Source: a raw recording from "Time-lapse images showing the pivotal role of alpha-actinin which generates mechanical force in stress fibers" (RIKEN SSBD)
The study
The authors compare mouse C2C12 myoblasts expressing an shRNA against all four isoforms of the actin crosslinker alpha-actinin (a knockdown, not a knockout) with cells expressing a non-targeting shRNA. The collection holds confocal time-lapse of stress fibers, FRAP of GFP-actin, and 4-hour migration movies on glass or 2.3 kPa polyacrylamide gel.

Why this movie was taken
It is one of several recordings for a single-cell migration assay, here the knockdown on glass. Cells were seeded sparsely on fibronectin-coated glass and grown overnight. Grey is phase contrast (Nikon BioStation IM, 37 C, 5% CO2); there is no fluorescence. The single panel is 353 x 265 µm, 0.441 µm per pixel, with 25 frames 10 min apart, from 0 to 240 min. No stimulus or drug is recorded. Of 7 focal planes 2 µm apart, the sharpest overall is shown throughout. Contrast is fixed, so bright halos can clip; drift and background are uncorrected. Whole-field brightness changes are probably instrumental, and stationary blurred rings or shading are probably out-of-focus material or optics (both inferred).

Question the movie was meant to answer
How do sparse alpha-actinin knockdown myoblasts move and change shape on glass over 4 hours, for comparison with control cells and with the soft gel?

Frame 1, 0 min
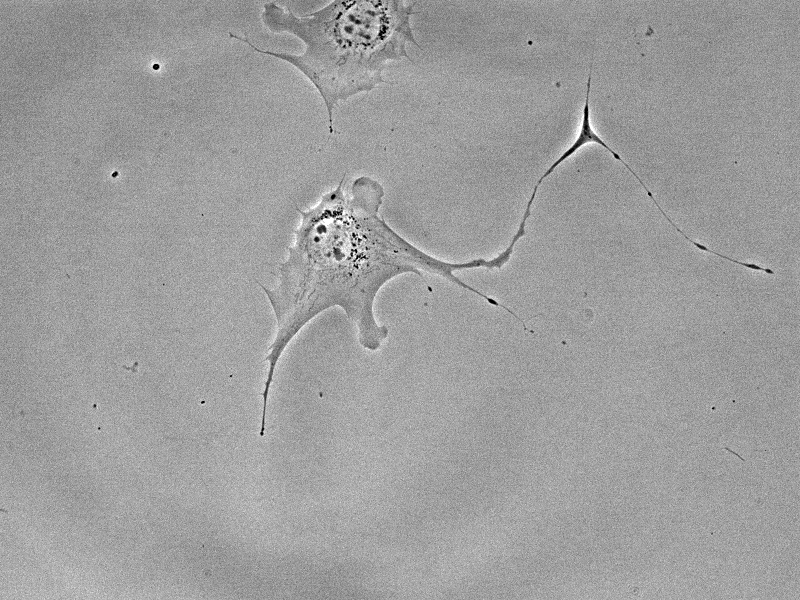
These are C2C12 myoblasts, single crawling cells that push out actin-driven protrusions, grip fibronectin through integrin adhesions, and use myosin II to pull the body forward and free the rear. Alpha-actinin normally crosslinks actin filaments in stress fibers and helps link actin to adhesions, so its knockdown should test how well a cell converts contraction into coordinated traction and tail release on stiff glass. Phase contrast shows shape and dense organelles, but not actin, adhesions or how complete the knockdown is.

The central cell is well spread but has no single dominant front. Rounded, thin lobes, probably lamellipodia, sit on opposite sides of the body, while concave edges stretch between tapered, anchored tips, suggesting that some tension remains. Its nucleus with dark nucleoli is ringed by granules, probably lysosomes or lipid droplets. Beaded, thread-like processes look like tails that stayed attached as the cytoplasm withdrew, though one frame cannot show that history. One long process reaches a compact, three-armed dark body roughly 120 µm from the nucleus; with no clear nucleus there, it could be a stranded part of this cell or a separate thin cell touching it. The neighbor, cut off by the field edge, is similarly spread and spiky. Direction and speed are still unknown.

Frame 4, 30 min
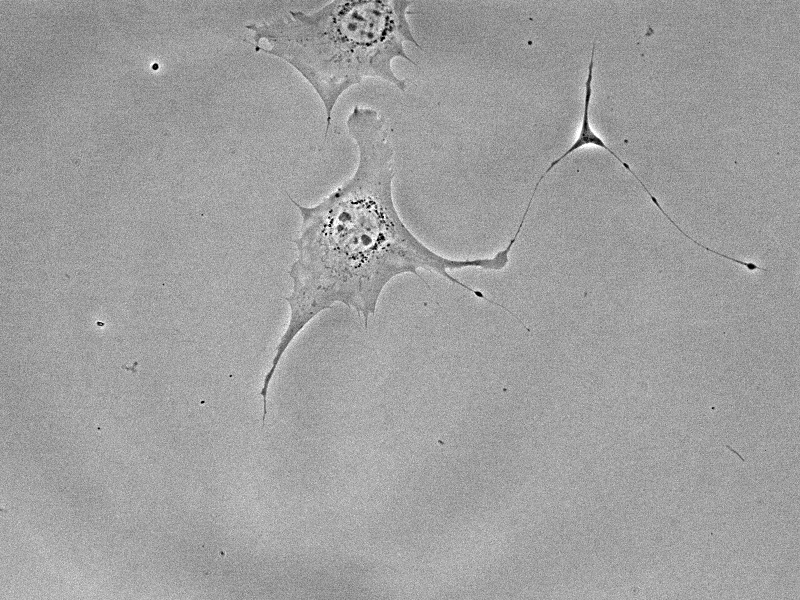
The central myoblast is now choosing a front: of its two opposing lobes, one wins and the other fails. The lobe facing the neighbor advances about 14 µm in the first 10 min, then 8-9 µm per 10 min, a pace and thin, ruffled tip typical of an actin-driven lamellipodium. Over the same first 10 min the opposite lobe collapses to a spiky edge, probably because its adhesions failed or Rac activity and membrane tension shifted toward the winner.

The nucleus barely moves at first, then shifts roughly 10 µm, partly toward the new front, so protrusion leads and the body follows. Some forward force on the nucleus therefore persists in this cell.

Rear release lags. The far part of the long process thins to a beaded thread but stays attached at both ends, supporting the earlier idea of cytoplasm withdrawing from anchored tails. The three-armed body stays in place, its identity still unresolved.

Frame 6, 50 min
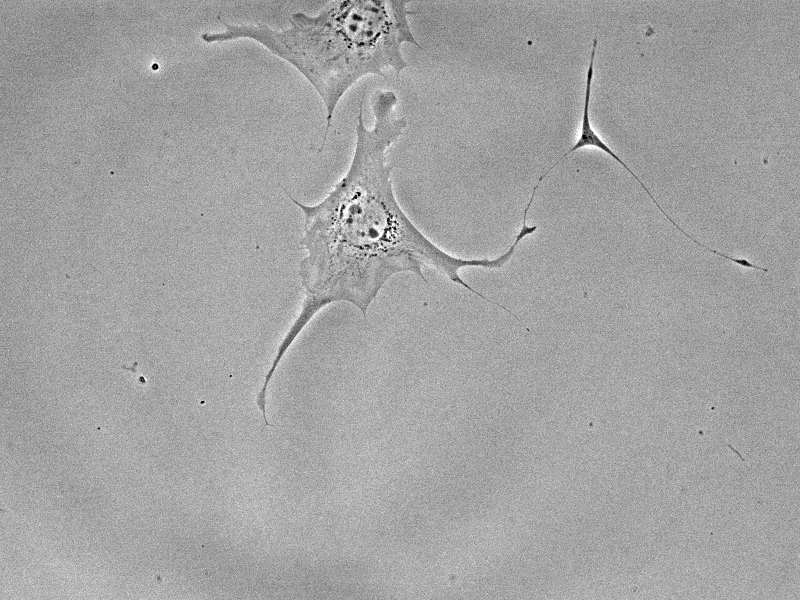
The central myoblast loses some of its polarity: the front stalls and narrows while a second site competes with it. Over the first 10 min the leading lobe stops advancing and splits into a tapered spike and a narrow lobe; that lobe then regains about 9 µm toward the neighbor, with no clear contact. Meanwhile the side process fans out about 15 µm along its thread, then collapses to a thin forked tip. Probably actin polymerization still starts protrusions readily, but new adhesions do not stabilize them. Without a control here, that cannot be pinned on alpha-actinin loss.

This corrects the reading of that process as simply a withdrawing tail: it can protrude again. Its sister thread does fit withdrawal, since its dark bead slides toward the cell body and apparently merges, leaving the far tip anchored.

The nucleus moves only about 5 µm, between the front and the side process, while the tail opposite the front holds. The neighbor extends a narrow arm roughly 20 µm, faster in the second 10 min.

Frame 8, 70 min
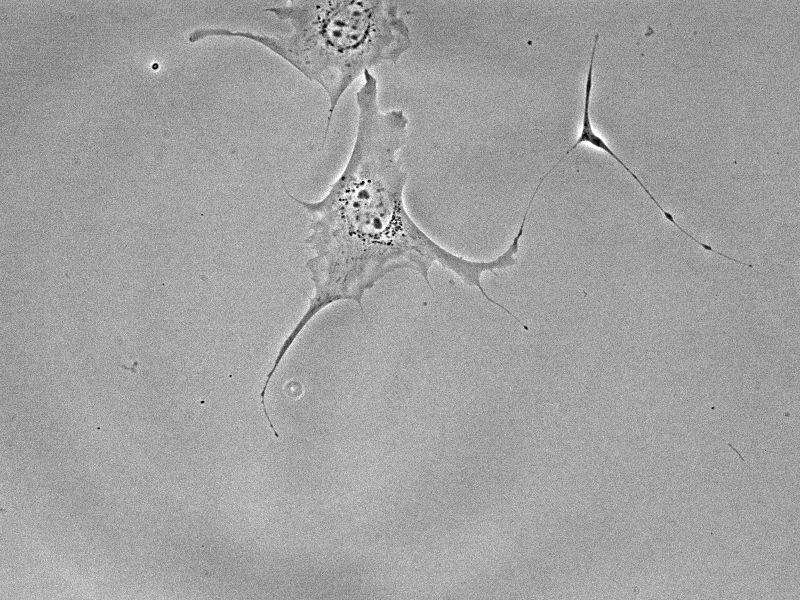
The central myoblast now appears to reach its neighbor. Its front splits into two narrow prongs that converge on the neighbor's edge by 60 min, then merge into one broader sheet with a dark, pointed tip by 70 min. Phase contrast cannot show whether the membranes adhere. Over 20 min the neighbor's nucleus shifts about 7 µm toward its long arm, which draws back and then re-extends; this could be contact repulsion, but that arm was already growing.

The central nucleus holds still, then moves about 5 µm toward the front, so body transport still lags protrusion. The side threads remain sites of actin assembly: a lobe advances roughly 17 µm along the sister thread, then loses over half of that. This corrects my reading of that thread as purely withdrawing; its surviving adhesions probably guide new protrusions. Even the rear protrudes briefly: the opposite tail's tip opens into a small fan at 60 min, then thins to a beaded thread ending about 7 µm beyond its 50 min tip, so it gains ground rather than releasing.

In the three-armed body, a bead slides inward about 25 µm in 10 min and the far tip retracts about 7 µm, suggesting cytoplasm draining under tension. Its identity stays open.

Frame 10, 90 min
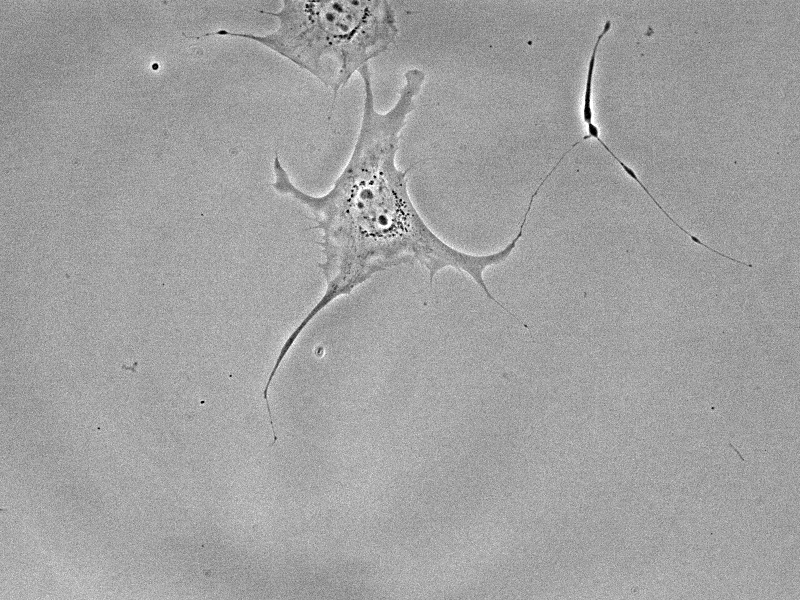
The central myoblast turns its broad front into two competing arms and adds a third protrusion. The arm at the neighbor thins into a taut strand, consistent with an adhesive hold. Beside it, a lobe advances roughly 16 µm in 10 min, then nearly stalls and narrows; a spike on the opposite flank then widens and extends about 12-15 µm. Actin assembly is probably vigorous but poorly confined to one front. The nucleus moves only 2-3 µm and the tail holds, so these pulls probably largely cancel.

The neighbor's nucleus moves about 7 µm away from the contact, while its long arm collapses to a beaded strand with fine retraction fibers. This weakens my link between its movement and that arm; contact repulsion remains possible.

The three-armed body first extends a thin tip, then dark cytoplasm fills that arm. So inward draining was too simple: its contents can redistribute outward. This suggests motile activity, but a small cell and an active fragment both fit.

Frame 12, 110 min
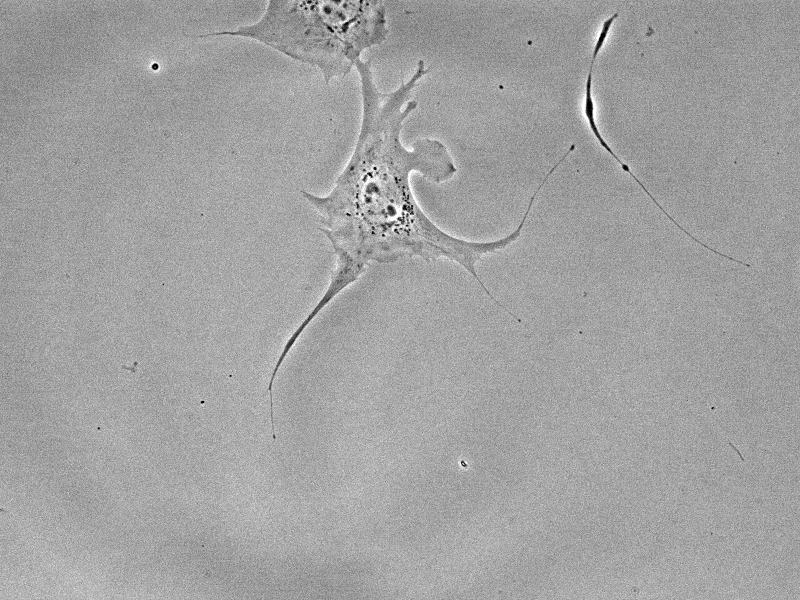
The central myoblast turns a thin spike into a new lamellipodium while withdrawing older protrusions, so its polarity swings toward the flank. The spike extends about 7 µm by 100 min, then fills into a rounded lobe nearly 20 µm wide, probably as branched actin assembly spreads from it. The opposite spike first thins to a dark-tipped thread, then retracts roughly 14 µm. Both front arms broaden at 100 min and narrow again by 110 min, so protrusion still outpaces stabilization. The nucleus moves only about 4 µm, mostly early, and the tail holds. An arm still reaches the neighbor, which weakens simple contact repulsion.

The long side thread loses its hold on the three-armed body: its tip recoils about 6 µm by 100 min, then stops, suggesting limited tension or a remaining adhesion. The body pulls into a two-ended spindle, with beads apparently sliding inward while its upper tip extends about 5 µm. It now behaves as a physically separate unit, though a small cell and a shed, motile fragment both still fit.

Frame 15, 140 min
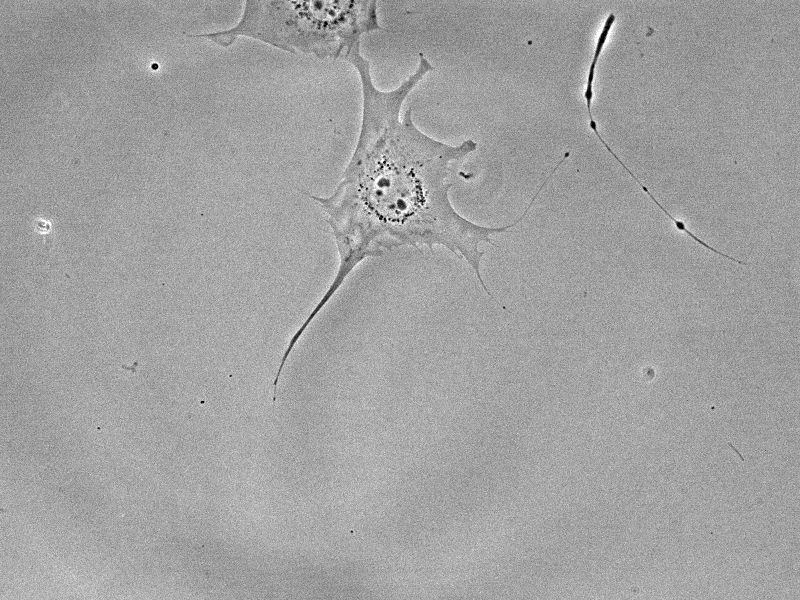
The central myoblast consolidates a new front while only the thinnest part of its rear gives way. By 120 min the flank lobe's narrow neck has widened into a broad lamella; the concave edge below it advances roughly 17 µm over 30 min, slowing late. By 140 min one corner extends a blunt spike, while the edge between turns concave and ragged. Adhesion there probably lasts longer than in earlier lobes. Opposite, the beaded end of the tail's fine outer thread draws in about 17 µm, faster after 120 min, whereas the thicker tail behind it moves in only about 4 µm. Outermost adhesions are probably yielding to tension, but the main rear attachment holds. The nucleus moves only about 6 µm toward the flank, mostly before 130 min. Arms near the neighbor persist and the side processes withdraw, so competing pulls remain.

The detached spindle does not keep compacting, as I suggested. Its middle thins while a bead travels about 35 µm toward the lower tip, fastest from 120 to 130 min, and dark material remains at the upper end. With both tips nearly fixed, this could be motor-driven transport or membrane pearling under tension; a cell and a fragment both still fit.

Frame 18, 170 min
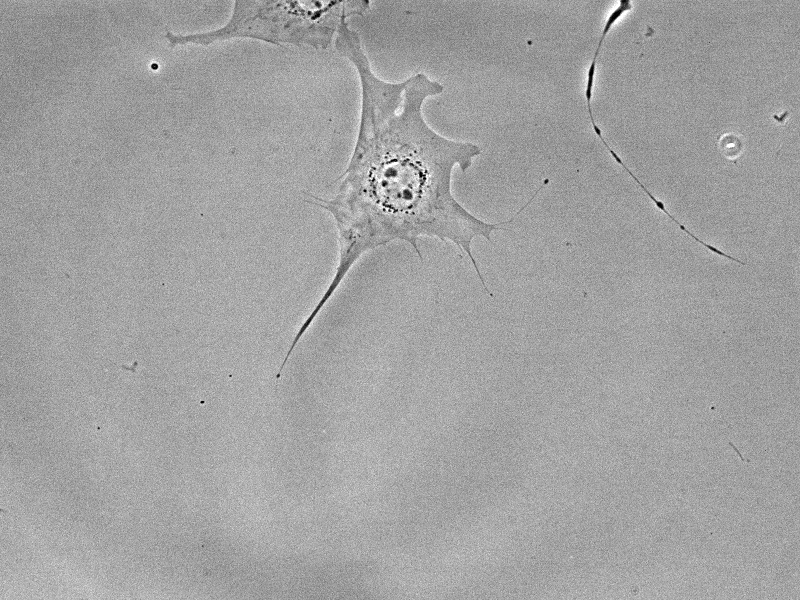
The central myoblast stops short of a full migration cycle: its main rear adhesions still largely hold. The tail's fine outer thread fades, but its dark tip draws in only about 3 µm, and the flank spike broadens without gaining ground. The nucleus moves only about 5 µm, mostly toward the neighbor.

Actin assembly moves to the notch beside the free front arm. A small spike there grows into a lobe, advancing roughly 11 µm by 160 min while that arm shrinks; by 170 min they form one sheet around a gap, by fusion or overlap. Both side threads shorten, by about 15 and 8 µm, gradually speeding up, which suggests sliding or serially failing adhesions under tension. The other arm keeps reaching the neighbor, whose own long arm re-extends on the far side.

In the detached spindle, the lower bead gives way to a chain of beads, which fits pearling or serial transport. Its upper end first rounds, then extends and fans out, so it remains motile; its identity is still open.

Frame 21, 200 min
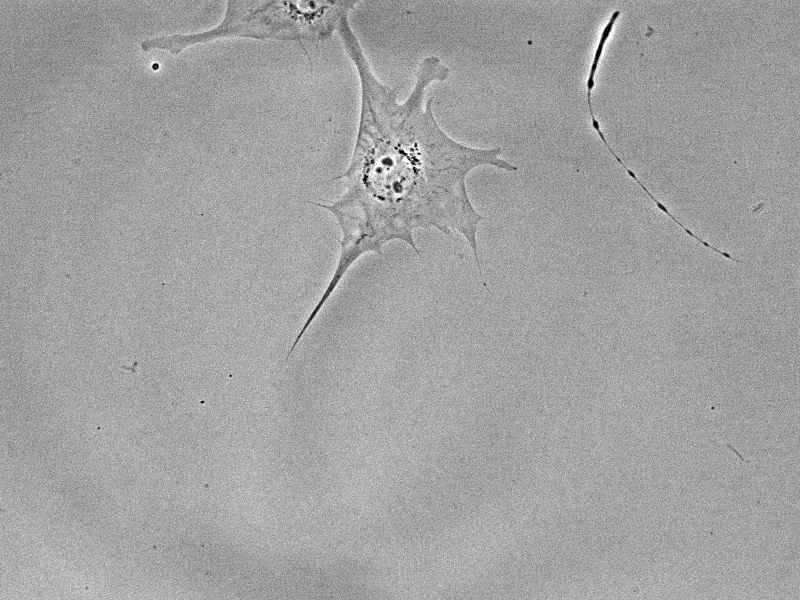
The central myoblast keeps extending arms while clearing older attachments. Its flank spike surges about 15 µm by 180 min, adds about 6 µm, then stalls as a narrow arm, so protrusion again outpaces stable spreading. The sheet beside the notch also proves temporary: its outer bridge opens by 180 min, then a rounded lobe regrows about 9 µm, perhaps reusing surviving adhesions.

The long side thread finally lets go. Its tip bead recoils about 13 µm per 10 min and is gone by 200 min, either absorbed or shed. The sister bead creeps inward along a still-anchored fiber, and the tail shortens about 8 µm, so rear adhesions slip rather than fully release. The nucleus advances only late, about 6 µm toward the neighbor after 190 min, as granules gather on its front-arm side. This may reflect a changed force balance.

The neighbor stays in apparent contact while its far arm grows about 11 µm. The detached spindle's upper fan retracts and fills into a thick rod, so that front was transient; its lower beads persist.

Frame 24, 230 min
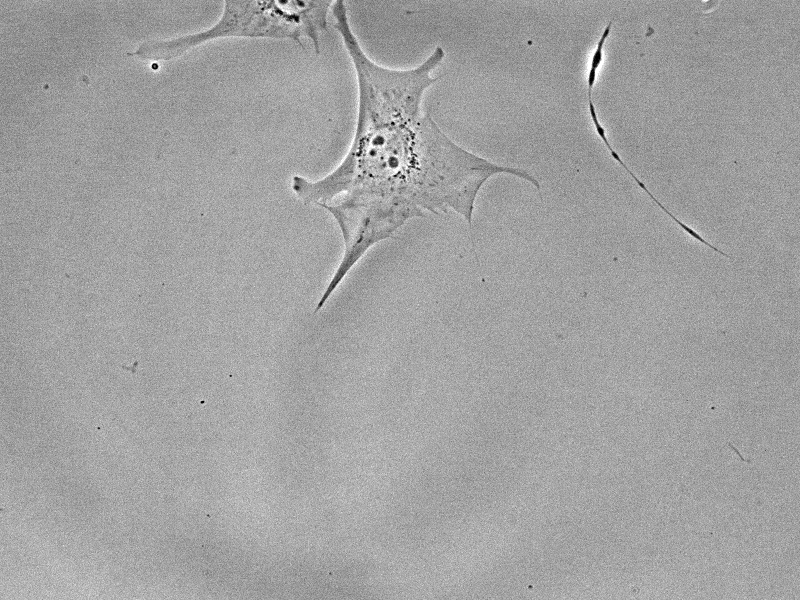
The central myoblast now couples advance at the front to slipping at the rear, its best-coordinated movement so far, though its nucleus travels no faster than in the first half hour. The web between its two front arms fills steadily by about 14 µm, while the nucleus follows at 3-4 µm per 10 min, about 10 µm in total. The tail draws in by roughly 6, then 9 and 9 µm, and the scalloped rear edge smooths, probably as myosin tension peels weakening adhesions. Enough traction therefore remains to move the body, though neither myosin nor the depth of the knockdown is visible here.

Polarity remains incomplete. A dark-tipped bud appears beside the nucleus by 210 min, swings rearward, then ends about 14 µm farther out by 230 min, while the opposite flank arm lengthens about 13 µm. The sister thread withdraws, leaving its bead nearly stationary: an anchored remnant, rather than cargo still creeping inward.

The neighbor's nucleus shifts about 7 µm away as its far arm collapses and refills; a gap now appears beside the touching arm, though contact may persist outside the field. In the spindle, lower beads coalesce while the upper rod divides, favoring pearling-like redistribution without excluding transport.

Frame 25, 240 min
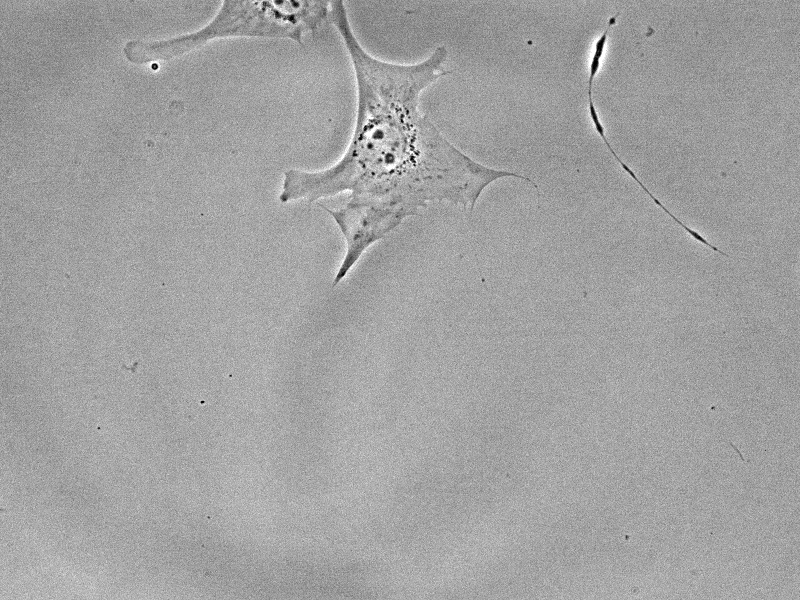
The central myoblast ends the movie with its rear yielding faster than its front advances. The tail draws in about 14 µm, its quickest step in this run, and becomes short and blunt but still pointed, so adhesions near its tip are probably slipping or failing in series under myosin tension. The nucleus moves only about 2-3 µm toward the neighbor and the front web about 2 µm, so rear retraction mostly shortens the cell.

Polarity stays divided. The bud beside the nucleus extends about 5 µm and spreads into a blunt lamellipodium, while cytoplasm drains from the opposite flank arm, leaving a thin, apparently anchored fiber. Protrusion and rear withdrawal both continue, with weak coordination, so actin assembly and contraction probably still operate; this movie cannot say whether alpha-actinin loss causes the poor coordination.

The neighbor's far arm swells from a point into a rounded lobe. The arm that touched the neighbor now runs out of the field with a gap beside it, so contact can no longer be confirmed. In the spindle, a bead separates at the upper tip while middle beads shrink, continuing the pearling-like redistribution; its identity remains unresolved.

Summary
These C2C12 myoblasts crawl by actin-driven protrusion, adhesion to fibronectin, and probably myosin-driven traction and rear release. The central cell's opposing lobes (0 min) resolved within 30 min, as the lobe facing the neighbor advanced and the other collapsed. The front then split and appeared to touch the neighbor by 60-70 min. A flank lamellipodium formed at 100-110 min and broadened by 120 min, but its spike stalled as a narrow arm after 180 min, while arms toward the neighbor persisted. The tail tip put out a brief fan at 60 min; its outer thread drew in about 17 µm from 110 to 140 min while the thicker tail moved only about 4 µm. The tail itself slipped about 8 µm from 170 to 200 min and about 38 µm from 200 to 240 min. A front web filled and the nucleus followed by about 10 µm at 200-230 min, the best-coupled advance, although a new flank protrusion competed with it. The long side thread lost its distant link by 100 min and was gone by 200 min. The detached spindle kept protruding and redistributing its contents. The neighbor's nucleus moved about 35 µm sideways; apparent contact lasted until a gap opened and the arm left the field near the end.

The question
The movie answers this partly. The central knockdown myoblast migrates: its nucleus moves about 47 µm net in 4 h, roughly 0.2 µm/min, against stationary debris. Movement is uneven: about 22 µm by 70 min, slower to 200 min, then about 13 µm by 240 min. Its direction is fairly persistent (net distance about 0.7 of the path) although its outline is not; protrusions repeatedly start, split and collapse (70, 110, 200 min), and the tail slips late (200-240 min). Only one cell stays fully in view, and apparent contact makes it imperfectly single. For comparison, four nuclei in two control recordings on glass move about 25, 76, 84 and 111 µm net, and four in three other knockdown recordings about 8-39 µm. The difference is suggestive at most: few cells were compared, many touch others, knockdown level is not shown, and the soft gel was not examined. It does not establish that alpha-actinin loss causes this behavior.

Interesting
1. The detached body acts like a protrusive unit without a clear nucleus: its upper tip advances about 10-15 µm beyond its early thread by 110 min and its lower tip draws in about 21 µm by 240 min. It could be a shed cytoplast; cytoplasts are reported to polarize and migrate on flat surfaces (PMC7500557). In another knockdown recording, a rounding, dividing cell severs its arms, and the stranded pieces fan out and retract without a visible nucleus, so fragments like this do arise in these cultures. I lean toward a fragment, but this one's origin was not filmed. DNA and membrane dyes, with imaging begun earlier, would decide.

2. Beads in the body's arms travel both ways, merge and divide (inward about 25 µm at 50-60 min, outward about 35 µm at 110-140 min). This could be membrane pearling under tension or motor-driven transport. I lean modestly toward pearling. A long process in a control recording is beaded too, so beading is not specific to the knockdown. Labelled membrane and microtubules, nocodazole, and changes in osmolarity or tension would separate the two.

3. The two myoblasts stay apparently linked from about 70 min to at least 210 min while the neighbor moves away, and the central cell keeps its arm there. This could be an adhesive tether that biases direction, perhaps an early cadherin contact, or chance overlap. Confidence is low. Image labelled M- or N-cadherin, laser-cut the arm, and compare isolated cells.

